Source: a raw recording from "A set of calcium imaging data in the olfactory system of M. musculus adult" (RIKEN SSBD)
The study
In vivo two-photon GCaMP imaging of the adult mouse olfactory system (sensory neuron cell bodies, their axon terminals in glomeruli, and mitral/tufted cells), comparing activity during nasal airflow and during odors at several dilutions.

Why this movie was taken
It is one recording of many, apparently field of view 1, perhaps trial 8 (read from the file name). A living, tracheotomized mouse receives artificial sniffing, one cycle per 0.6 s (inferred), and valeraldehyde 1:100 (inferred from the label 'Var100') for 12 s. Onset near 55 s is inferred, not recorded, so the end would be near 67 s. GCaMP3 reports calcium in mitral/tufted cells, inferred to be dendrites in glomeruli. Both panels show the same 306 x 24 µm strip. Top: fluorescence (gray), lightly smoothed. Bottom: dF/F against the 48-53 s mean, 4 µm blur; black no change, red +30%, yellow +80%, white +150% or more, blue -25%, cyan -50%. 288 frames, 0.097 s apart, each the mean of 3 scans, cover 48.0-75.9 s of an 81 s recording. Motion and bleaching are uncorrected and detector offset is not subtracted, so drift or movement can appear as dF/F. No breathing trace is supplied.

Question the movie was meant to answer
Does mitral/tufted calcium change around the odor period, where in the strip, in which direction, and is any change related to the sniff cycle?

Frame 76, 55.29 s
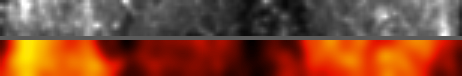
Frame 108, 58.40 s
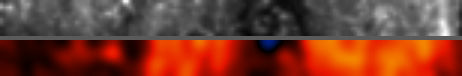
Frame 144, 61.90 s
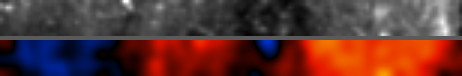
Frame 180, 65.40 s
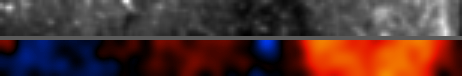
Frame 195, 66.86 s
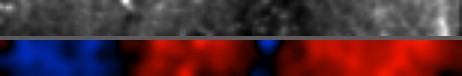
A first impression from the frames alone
Central tufts fire about half a sniff out of step with both neighbouring territories throughout the odor. Seen: at onset the central tufts stay near or below baseline until 55.0 s and rise only as the territory near the brightest process sags. They then pulse about 0.3 s after their neighbours in nearly every 0.6 s cycle until 67.15 s (for example 55.97 s against 56.75 s, and 66.86 s). Established: glomeruli can receive input at different latencies, and tufted and mitral cells can prefer different sniff phases. Inference: this may be a slow-input glomerulus, a mitral-rich territory, or tufts released from lateral inhibition in each pause. At this sniff rate, a fixed 0.3 s delay and a fixed half-cycle phase look the same.

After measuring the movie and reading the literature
One central region pulses opposite its neighbours
In one field of a mouse's olfactory bulb, a central patch brightened about 0.3 s (half a sniff) after its right-hand neighbour in all 80 sniff cycles measured during a single odor over four trials, and nearly as regularly after its left-hand neighbour; what causes the delay was not tested.

Limits first. Everything here is one field and one odor in four trials. The tests that would identify the cause (several sniff rates, sensory-axon imaging, an airflow trace, blocking GABA receptors) could not be run, and no movie that should lack the effect was offered.

Output neurons of the olfactory bulb fire in step with breathing, and glomeruli may prefer different moments of the sniff. The first reader saw a central patch pulsing out of step with both neighbours. That is confirmed. Every right-hand pulse was followed by a central pulse 0.2-0.4 s later: 20/20 cycles in the main movie, 80/80 over four trials, medians 0.301-0.319 s of a 0.6 s cycle. Against the left patch the count is lower, 73/82, with most misses just above 0.4 s. Halves of one territory agree within 0.03 s. The lag map is a step: about 0 to 75 µm, about 0.3 s from 87 to 182 µm, about 0 from 194 µm.

The delay exists from the first sniff: the centre rises 0.34-0.43 s after the right patch in 4/4 trials. The reader's 'below baseline' at onset is not supported; the centre is simply flat.

Could processing create it? Each frame averages three scans, the image is smoothed, and only 28 s of 81 s are shown. These steps treat all territories alike; both panels give the same lag, and further averaging leaves it unchanged. Excerpting cannot invert one territory, but it leaves the rest of the recording unseen. In-plane motion is negligible. Axial motion is untested.

The mechanism is inferred. A separate glomerulus with its own late timing fits best. Against it, 0.3 s exceeds the 127-187 ms spreads of the nearest paper opened, PMC8059884, though superficial tufted cells can vary more. Release from inhibition by the visible neighbours is weakened but not excluded: the lag survives the left patch's collapse, no dip or rebound is seen, and central pulses grow with the preceding right pulses (pooled rho 0.38, 72 non-independent cycles). Cell type and outward-flow drive are open.

In clean air the centre has a faint rhythm, about 2.7%, lagging the left by 0.22-0.25 s in 4/4 trials. This hints at an airflow-related phase, but differs from the odor lag of 0.32-0.34 s, and post-odor phase is inconsistent.

The probable source paper could not be opened; its title and the Fig5-S5 label suggest sniff phase was the purpose. Glomerulus-specific timing is known. What remains is a clean, repeatable, unusually large example.

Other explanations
1. Release from inhibition by the two visible neighbours in each pause (about 0.12). For: opposed rhythm, also weakly in clean air; low central baseline could hide a dip. Against: the lag holds while L's response collapses; no detectable dip at onset or rebound at offset; central peaks are larger, not smaller, after larger R peaks (pooled rho 0.38, p=0.0009, 72 cycles; vs L rho 0.40; per-trial values 0.27-0.39 not significant). Cycles are not independent, and a shared decay or drive could yield this sign, so it does not exclude inhibition. Unseen glomeruli could also inhibit.

2. Inhibition from unseen glomeruli, or a mixed circuit (about 0.08): not testable.

3. Mitral-rich versus tufted-rich territories (about 0.08). PMC7378796 reports different phases for the two types under anaesthesia. Against: lag switches by whole territory, with halves of C within 0.01 s. Cell type not readable.

4. Odor or mechanical drive in the outward-flow half of artificial sniffing (about 0.08). For: half-cycle offset and weak clean-air rhythm. No airflow trace; bidirectional flow unknown.

5. Motion, focus, crosstalk or processing artefact (under 0.03). Against: sharp borders, positive mean C response, negligible in-plane motion, same lag in both panels. Axial motion untested.

6. Slow kinetics in C alone (about 0.02). Against: C onset itself is late and C falls promptly in each cycle.

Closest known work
Nearest opened: PMC8059884 (passages). Same: lags between glomeruli repeat on every sniff, and calcium timing tracks glutamate input. Differs: onset spread 127 ms and peak spread 187 ms, awake mice. Left as new: only a larger, half-cycle example with sharp borders between adjacent territories, in one field and one odor; the clean-air counterpart is a lead.

PMC6597857 (passages). Same: artificial inhalation, diverse tufted/mitral latencies (SD 217 ms for superficial tufted onset), some cells suppressed by clean-air inhalation. This spread makes 0.3 s less exceptional. Differs: 0.25 Hz, mostly cell bodies.

PMC7378796 (passages). Same: sniff-phase preference by calcium; mitral and tufted cells separate. Differs: cell types, not adjacent territories.

PMC6397951 (passages). Same: glomerulus-specific onset latency, about 150 ms overall. Differs: juxtaglomerular cells.

PMC6768483 (passages): axon response times differ by odor and region. PMC3610170 (passages): sniff-locked mitral/tufted glomerular signals.
Iwata et al. 2017: probable source, not opened. PMC6474342, PMC3208311, PMC6674558, PMC5830510: tried, not available.

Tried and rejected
In-plane motion, identical consecutive frames and saturation as causes. Lag drift in odor: none. Inhibitory dip at onset: none detected. Negative coupling of C to R: the sign is positive. Temporal averaging as cause: a further two-frame average leaves 0.297-0.314 s. Trial 10's 'first C peak' at 54.91 s is a pre-response fluctuation, not the odor response (a check traces). The dark gap's pre-odor rhythm was too noisy to use. First motion script failed on an argument and was rerun.

